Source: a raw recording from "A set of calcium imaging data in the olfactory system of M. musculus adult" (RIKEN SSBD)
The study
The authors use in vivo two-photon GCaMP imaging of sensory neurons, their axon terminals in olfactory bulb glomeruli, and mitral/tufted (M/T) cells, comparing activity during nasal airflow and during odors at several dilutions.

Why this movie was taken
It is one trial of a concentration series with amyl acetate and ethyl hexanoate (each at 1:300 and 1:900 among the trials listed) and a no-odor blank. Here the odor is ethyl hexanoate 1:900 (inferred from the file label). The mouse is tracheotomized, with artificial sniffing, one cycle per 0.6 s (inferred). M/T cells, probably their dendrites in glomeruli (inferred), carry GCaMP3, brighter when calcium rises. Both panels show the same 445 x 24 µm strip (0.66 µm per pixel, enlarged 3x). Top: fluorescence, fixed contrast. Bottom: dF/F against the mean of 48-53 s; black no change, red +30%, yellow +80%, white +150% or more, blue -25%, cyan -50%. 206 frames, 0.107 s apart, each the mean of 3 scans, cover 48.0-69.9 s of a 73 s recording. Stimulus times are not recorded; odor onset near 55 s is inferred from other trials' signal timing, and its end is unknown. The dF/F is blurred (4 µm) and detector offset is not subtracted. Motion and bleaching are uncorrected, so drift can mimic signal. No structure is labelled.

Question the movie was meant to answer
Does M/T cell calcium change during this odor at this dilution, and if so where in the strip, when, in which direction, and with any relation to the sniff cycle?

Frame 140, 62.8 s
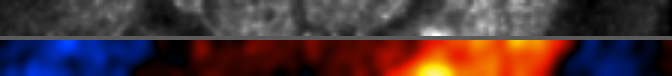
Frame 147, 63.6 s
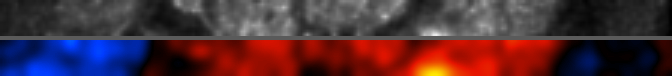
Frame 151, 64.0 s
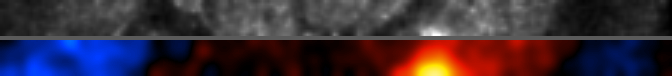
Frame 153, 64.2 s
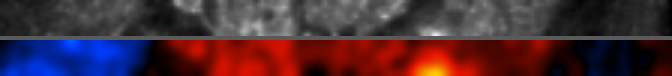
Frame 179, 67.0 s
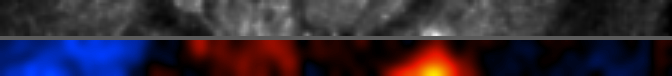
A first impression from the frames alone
One glomerulus falls below its pre-odor level and loses its airflow pulses for about 8 s after an excitatory odor response. Seen: M/T dendrites in the end patch reach about +85% during odor, collapse near 61.7 s and cross baseline near 62.3 s. They then settle 15-20% below their pre-odor mean with almost no 0.6 s ripple through 69.9 s. Pre-odor dips reached at most about 8%, so the loss exceeds a simple return to the airflow trough. The central patches keep pulsing, so airflow still arrives. Earlier comparison: the same undershoot follows the 1:300 trial but not the amyl acetate or no-odor trial. Inference: the odor silences tonic as well as airflow-locked drive here, through receptor adaptation, presynaptic inhibition of sensory terminals, inhibition of M/T cells, or a hyperpolarization of M/T cells after strong firing.

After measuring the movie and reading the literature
After one odor, a glomerulus stops following airflow
In both ethyl hexanoate trials opened from one mouse, once the odor response ended, the output-cell dendrites of one glomerulus fell about 17% below their starting level and nearly stopped pulsing with the artificial sniffs for at least 6 seconds, while neighbouring glomeruli kept pulsing.

What is missing comes first: no sensory-axon recording, inhibition block or flow trace goes with these trials, so the cause is untested. The sample is one glomerulus in one mouse.

In this tracheotomized mouse with artificial nasal airflow at one cycle per 0.6 s, mitral/tufted dendrites pulse with the airflow before odor; in the end patch the ripple amplitude is 5.7%. Ethyl hexanoate 1:900 raises the patch to +86%, with the ripple enlarged to 13%. The signal then crosses baseline at 62.2 s and stays between -19 and -14% from 64 to 70 s, ripple at a fifth of its former size. Most neighbours pulse as before or more strongly. The 1:300 trial repeats it: -17.2%, ripple at a tenth, crossing 1.2 s later. So 2 of 2 ethyl hexanoate trials show it and 0 of 3 controls (two amyl acetate, one blank) do. Of 16 patch-trials excited by over 20%, only these two show it.

The fall has the same spatial map in both trials (r 0.96) and is deepest where airflow ripple had been largest (r about 0.7), with no more than 0.2 px shift. Focus change is therefore unlikely, though patch contrast does drop. Frame averaging, blur or offset cannot produce it; the excerpt's end hides the full duration.

Measurements that narrow the claim: a small ripple remains and regrows (0.4 to 1.6%; 0.2 to 1.1% at 1:300). R1's small ripple also halves in the main movie, without undershoot. A blank and one amyl acetate trial lower the end patch 7-8% during the stimulus window, so it is sensitive to flow switching, but it recovers at once. And lost pulses alone predict about -8 to -10%, or nearly -15% for a slower indicator; extra loss of tonic drive is likely, not shown.

The favoured explanation, about even odds, is temporary loss of sensory input. Odor and airflow share a cAMP route in sensory neurons, and resting glomerular activity depends on airflow. Against it, the ripple survives during odor and fails only at offset; wild-type sensory neurons recover swiftly from repeated puffs; and a study of the same dendrites holds sensory adaptation insufficient. Bulb inhibition, including on sensory terminals, remains a serious rival. A generic after-effect of strong firing is less likely, since C1 and the bright spot, excited more, pulse more strongly afterwards.

Seconds-long inverted post-odor activity is already known (PMC13066794). What remains new is near-loss of airflow pulses in one glomerulus under imposed sniffing. The likely source paper could not be read and may plot these traces.

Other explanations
1. Presynaptic inhibition of sensory terminals, or inhibition of M/T cells (about 0.3). For: seconds-long OFF suppression in M/T glomeruli is known and attributed mainly to circuits. Against: must last >6 s and spare C1 and the bright spot, both strongly excited in the same trials. M/T suppression elsewhere was mostly accompanied by reduced glutamate (PMC8059884), which favours reduced input over direct M/T inhibition but does not separate presynaptic inhibition from sensory adaptation.
2. M/T intrinsic after-effect of strong firing (about 0.1). Against: C1 (+62, +75%) and the bright spot (+72, +70%) are excited more than the end patch (+52, +57%) yet pulse 1.6-3.2 times as strongly afterwards. R1 is a weak control (little ripple at rest). Glomeruli could differ in intrinsic properties.
3. Residual odor silencing sensory neurons by depolarization: a sub-case of the favoured account. For: the higher dose delays the crossing by 1.2 s and shows a late peak near 62 s; R1 stays raised for several seconds after. Against: the fall comes on washout.
4. Local focus shift or display effect (about 0.05). For: pattern correlation and contrast drop. Against: shift 0.2 px or less, neighbours stable, map of the fall reproducible between trials (r 0.96) and related to prior activity, absent in 3 of 3 controls.
5. Bleaching or general airflow failure (<0.02): controls do not fall and neighbours pulse.
6. The extra tonic loss is an indicator effect: stopping the pulses alone could give -8 to -10%, up to -14.6% with a slower indicator. This affects only the claim of lost tonic drive, not the lost ripple.

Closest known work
NEAREST, PMC13066794 (opened): awake-mouse M/T glomerular dendrites, 5 s odors; OFF responses anticorrelated with ON responses, lasting seconds, including ON excitation turning to OFF inhibition. Same: tissue, post-odor inversion, time scale. Differs: awake, sniffing not imposed. Left as new (in passages read): near-loss of airflow-locked pulses in one glomerulus, with imposed sniffing and pulsing neighbours as internal control.
PMC8059884 (opened): suppressive M/T calcium responses accompanied by reduced glutamate; scored essentially during odor.
PMC7198493 (opened): cAMP-dependent mechanical and odor responses of sensory neurons; silencing in OMP mutants or with PDE block; no odor-then-airflow test in passages read.
PMC4585128 (opened): 30 s odor reduces later glomerular odor responses for minutes; airflow response not tested in passages read.
PMC13116878 (opened): resting glomerular activity and airflow. PMC7378796 (opened): sniff-locking. PMC3610170 (opened): summation of sniff signals. PMC6597857 (opened): artificial inhalation, clean-air suppression. PMC8369031 (opened): adaptation review.
Not readable: PMC3761593 (odor afterimage), PMC4299258 (receptor mechanosensitivity); either could hold a closer precedent.

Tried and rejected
First colour decoding used wrong red and yellow anchors, giving large residuals; redone. Gray-panel dF/F gives a deeper fall (-28.6%) but probably has a black level subtracted, so was used for direction only. PROCESSING: 3-scan averaging (0.107 s frames) samples each 0.6 s cycle over five times and cannot remove a ripple from one patch and not its neighbours; spatial blur could mix only the patch edges, and the fall is present in all 60 blocks. The excerpt ends at 69.9 s, so duration and recovery are cut off. Undiscounted detector offset shrinks percentages; it cannot create a fall. Rejected: all excited glomeruli go silent (C1 and bright spot do not); pulses wholly abolished (a small regrowing ripple remains); pre-odor dip as proof of lost tonic drive. My earlier statement that R1 was excited as much as the end patch was wrong for the ethyl hexanoate trials (+37, +52 against +52, +57%) and is withdrawn. All ten searches were used.

